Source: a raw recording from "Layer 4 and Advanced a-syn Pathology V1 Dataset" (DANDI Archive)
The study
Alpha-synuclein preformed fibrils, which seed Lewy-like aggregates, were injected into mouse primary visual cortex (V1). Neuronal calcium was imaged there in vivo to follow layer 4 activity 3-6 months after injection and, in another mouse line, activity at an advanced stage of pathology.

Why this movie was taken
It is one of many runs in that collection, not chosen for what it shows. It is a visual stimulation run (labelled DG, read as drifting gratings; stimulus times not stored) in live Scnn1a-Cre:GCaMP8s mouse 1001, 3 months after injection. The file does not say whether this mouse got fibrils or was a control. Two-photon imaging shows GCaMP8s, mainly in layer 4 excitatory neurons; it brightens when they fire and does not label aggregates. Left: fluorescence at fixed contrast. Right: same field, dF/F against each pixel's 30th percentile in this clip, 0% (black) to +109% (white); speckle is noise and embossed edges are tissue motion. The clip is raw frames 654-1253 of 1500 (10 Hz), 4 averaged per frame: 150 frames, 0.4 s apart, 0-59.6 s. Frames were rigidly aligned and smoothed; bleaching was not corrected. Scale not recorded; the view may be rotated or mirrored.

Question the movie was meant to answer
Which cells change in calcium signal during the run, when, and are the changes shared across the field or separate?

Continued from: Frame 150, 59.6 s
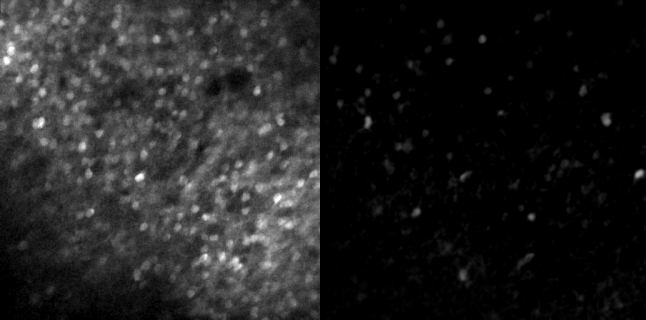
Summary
Layer 4 excitatory neurons integrate thalamic and local cortical input, and GCaMP8s reports their recent firing. Over 59.6 s this population showed two kinds of activity. Neuropil calcium, from dendrites and axons, rose and fell across much of the field, sometimes within a second: it was raised around silent somata at 0.0 s, lost by 1.2 s and back at 1.6 s. It fell widely again at 17.2, 27.2, 36.0, 43.2, 52.0 and 59.2-59.6 s. These swings tended to recur about every 4 s. Four other grating runs of the dataset share that period and one spontaneous run does not, so a repeating stimulus probably paces part of them. The somata formed a sparse, changing set. Recruitment was broadest at 4.8 s; more than twenty cells stayed active to 10.8 s and faded by 12.8 s, a central band brightened together at 19.6-20.8 s, and a scattered group switched on at 29.2 s while two neurons at opposite edges stayed active from 27.2 to 32.4 s. A local group fired strongly at 36.8 s, and another ensemble did so near 54 s. Many somata outlasted the neuropil falls, so shared input alone did not determine who fired. The tissue kept its lateral position to within a pixel; stimulus drive, network state and axial motion may all have shaped the shared signal.

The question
The movie answers this partly. Changes are both shared and separate: neuropil fluctuates broadly, though sometimes unevenly, while scattered somata switch on and off mostly at their own times. Once surrounding neuropil is subtracted, the average correlation between active cells falls from 0.22 to 0.02. Neuropil shared far more strongly than firing is also known in awake mouse layer 2/3 [PMC5519560]. The clearest evidence is 35.2-36.0 s and 42.4-43.2 s, when some neurons strengthen as neuropil falls, and 38.0-38.4 s, when adjacent neurons exchange activity. Small groups also change together, as at 19.6-20.8, 29.2 and 36.8 s. Near-uniform dimming at 44.4, 49.2 and 52.4 s remains ambiguous between lower drive, axial motion and lost background light. Without stimulus times, tuning or grating responses cannot be assigned, and this mouse alone says nothing about fibrils.

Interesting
1. Neuropil rises around somata that stay dark (0.0, 1.6, 24.8 s). Input may stay below these cells' spike threshold, or the neuropil signal may come from other cells' processes. I am moderately sure it is partly neural: quiet somata brighten by a smaller fraction than the neuropil beside them (about 21% against 29%), which a uniform gain change would not do. The vessel-like gap does not help, because it brightens too, probably with out-of-focus light. An inert red marker with running and pupil records would separate motion from arousal.

2. Some neurons stay active for seconds (5.6-9.2 and 27.2-32.4 s) while neighbours exchange. This could reflect tuning matched to a long grating or to successive ones, or raised excitability. The persistence is clear; its cause is not. Repeated gratings with logged times, alongside gray-screen periods, would test it in fibril and control mice, and would show whether the 4 s rhythm is the stimulus cycle.

3. Thin processes brighten with somata and can fade first. The clearest case is 25.6-27.2 s, when a process falls to about a third of its peak while its soma keeps three quarters; 36.8-37.6 s is similar, but at 54.0-54.8 s much of the apparent fade is loss of surrounding neuropil. Faster calcium clearance in thin dendrites would explain this, with low to moderate confidence because focus may shift. Faster imaging across several planes would test it.

